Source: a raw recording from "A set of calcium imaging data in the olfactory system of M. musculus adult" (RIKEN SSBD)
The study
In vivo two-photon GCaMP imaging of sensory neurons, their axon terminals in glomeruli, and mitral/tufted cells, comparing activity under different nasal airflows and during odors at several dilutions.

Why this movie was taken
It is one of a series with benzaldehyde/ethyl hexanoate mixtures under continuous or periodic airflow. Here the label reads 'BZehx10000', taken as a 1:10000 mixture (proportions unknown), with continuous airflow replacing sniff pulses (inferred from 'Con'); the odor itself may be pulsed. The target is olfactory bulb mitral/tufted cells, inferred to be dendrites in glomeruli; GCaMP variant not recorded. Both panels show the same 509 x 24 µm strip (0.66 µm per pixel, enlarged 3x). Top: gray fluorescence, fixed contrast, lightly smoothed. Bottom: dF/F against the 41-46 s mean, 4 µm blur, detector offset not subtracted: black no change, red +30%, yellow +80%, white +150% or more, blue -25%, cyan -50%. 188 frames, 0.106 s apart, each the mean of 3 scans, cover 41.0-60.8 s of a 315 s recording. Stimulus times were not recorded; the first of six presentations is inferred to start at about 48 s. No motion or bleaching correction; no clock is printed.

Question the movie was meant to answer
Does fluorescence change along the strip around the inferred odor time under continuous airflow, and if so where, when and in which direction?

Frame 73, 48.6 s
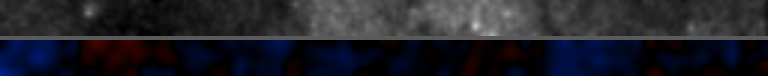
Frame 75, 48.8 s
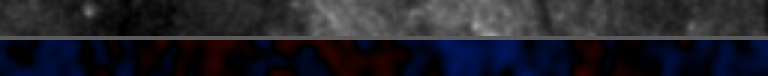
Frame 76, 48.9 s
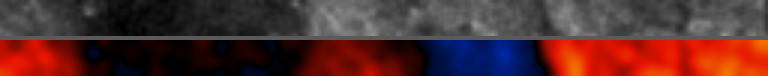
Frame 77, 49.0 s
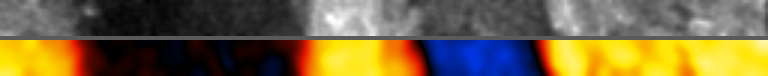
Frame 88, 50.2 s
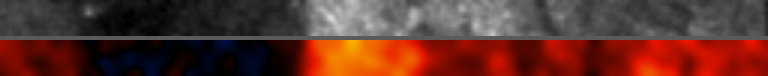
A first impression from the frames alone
One glomerulus is suppressed pulse by pulse, in counterphase with excited neighbors on both sides. The second tuft falls to about 16% below its mean at 49.0 s and, per the notes, about 20% at both peaks. It is back near its mean at 49.5 and 50.0 s while the first tuft is still strongly active. The dip fills the territory and has sharp edges. Scattered light from active neighbors would raise its signal, so the true fall may be larger. The quick recovery means the suppressing influence, or the loss of input, is itself phasic. Recovery also tracks the flanks' decline more than the first tuft's, which hints that the first tuft's activity is not what drives the suppression. The notes say this glomerulus follows airflow in the periodic recordings, so the odor may be blocking airflow-driven input.

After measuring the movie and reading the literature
Odor dims one airflow-following glomerulus between excited neighbors
When an odor mixture reaches the nose, one patch of the mouse smell center dims while patches on both sides light up, in two brief dips under steady airflow (2 of 2 movies) but in one unbroken dip when air is puffed like sniffs (2 of 2 movies).

Missing tests first. Nothing here identifies cause: there is no sensory-axon, glutamate or flow recording, no single-odor trial among the movies listed, and only one presentation per movie, apparently from one field. Correlation under a shared stimulus cannot separate lost input from inhibition.

The dip itself is real. In the mouse olfactory bulb, mitral/tufted dendrites gather in glomeruli. One such territory dims twice in the main movie, to -20% and -21%, returning to +1% between, against noise of 3.5% and a non-odor minimum of -11%. Neighbors rise to +76 to +136%. Three sub-regions agree, and a landmark moves about a tenth of a native pixel at most. A bright spot beside the left flank rises by a third, but it lies in that flank's halo.

Suppression occurs in 4 of 4 movies. Its timing splits by airflow: separate dips with recovery in 2 of 2 continuous movies, one unbroken dip in 2 of 2 periodic movies, where neighbors fall by 39-80% between pulses. Counterphase is thus not general. A slow indicator does not explain the unbroken dip: after odor the signal climbs from about -40% to +18% in two frames.

In both periodic movies this glomerulus follows airflow best (22-24%). During odor that rhythm falls to a tenth of normal. A region not excited by odor keeps 0.66 and 0.56 of its rhythm. Air therefore still pulses, but the loss there counts against a clean control: flow may weaken, or that region may be mildly suppressed (it shifts by -11% in one movie). The left flank follows airflow yet is excited, so following airflow does not by itself predict suppression.

Raw-data handling was checked. Frames average three scans (0.106 s), enough for 0.6 s pulses; no tuft pixel reaches the colour limit. The rhythmic baseline does exaggerate depth under puffs: relative to its own trough the fall is 18%, like the steady-flow dips. I withdraw a scattered-light correction, because residual airflow response explains that signal equally well.

The best account is odor suppression of ongoing, partly airflow-supported activity. Reduced sensory input and inhibition between glomeruli remain near even. The nearest paper opened, PMC8059884, reports suppressed glomeruli with matching glutamate falls; PMC11908152 favors interglomerular inhibition. What remains possibly new is the change from interrupted to unbroken suppression with airflow regime. The probable source, Iwata et al. 2017, could not be read and may show it. I class this as a new case of a known kind.

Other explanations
1) Inhibition from excited neighbors, 0.4. For: dips coincide with neighbor peaks in continuous movies. Against, weakly: in periodic movies the tuft stays down while neighbors fall by 39-80% between pulses; slow or saturated inhibition could do this. 2) Altered nasal airflow at odor valve switching as main cause, 0.08; as a contributor, open: the untouched region's rhythm falls to 0.56-0.66 of normal, which a weaker flow would explain. Against as main cause: the tuft falls to 0.1, and the left flank, also an airflow follower, is excited. No flow trace exists, and the test is impossible in continuous movies, where there is no rhythm. 3) Focus or motion, <0.03. 4) Blood absorption, <0.02: recovery within 0.2-0.3 s, territory-sharp. 5) Display, averaging or baseline artefact as cause, <0.02, though baseline choice does inflate depth in periodic movies. The first reader's suggestion that the first tuft is not the driver is unsupported: its best correlation is as strong as the flanks'.

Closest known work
Nearest, opened (passages): PMC8059884, glutamate and calcium imaging in the same M/T glomeruli. Same: odor-suppressed glomeruli (21% of pairs awake, 1.8% anesthetized), nearly always with glutamate suppression. Differs: no comparison, in the passages read, of steady against puffed flow, nor of loss of an airflow rhythm. PMC11908152 (opened, passages): purely suppressed M/T glomeruli, explained by interglomerular inhibition. PMC13116878 (opened, passages): airflow-dependent basal glomerular activity from which odors may subtract; summarises Iwata 2017. PMC7335155 (opened, passages): antagonism in mixtures at sensory neurons. PMC3610170 (opened, passages): M/T imaging and sniff dynamics, no direct match in passages read. PMC8578712, PMC6367436: abstract openings only. Left as possibly new: suppression that is interrupted under steady flow but unbroken under puffed flow in the same glomerulus.

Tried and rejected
First colour decoding replaced. My earlier scattered-light correction to about -28% is withdrawn: its slope (about 0.10) is flat across the territory rather than edge-weighted, and expected airflow and neighbor signals are collinear (r 0.82-0.88), so a residual airflow response explains it equally; rise at the extreme right edge (0.20-0.23) does look like spill. 'Deeper dip under puffs' withdrawn after comparison with own trough. An earlier tuft width of 67 um was wrong (display pixels taken as native); about 22 um in view. Untouched region as airflow control: neighbor correlation 0.52-0.92 in periodic movies, but in a joint fit airflow explains it (0.63-0.67) and the flank does not (-0.04 to 0), and its neighbor correlation is negative in continuous movies (-0.10 to -0.69), so it is not plain leakage; in movie 19 it itself falls to -8%, and in movie 20 it shifts by -11%, hence it may be mildly suppressed too. Column correlation of airflow amplitude with odor change (-0.57, -0.61) is dominated by few territories and not used. Onset order not decisive.

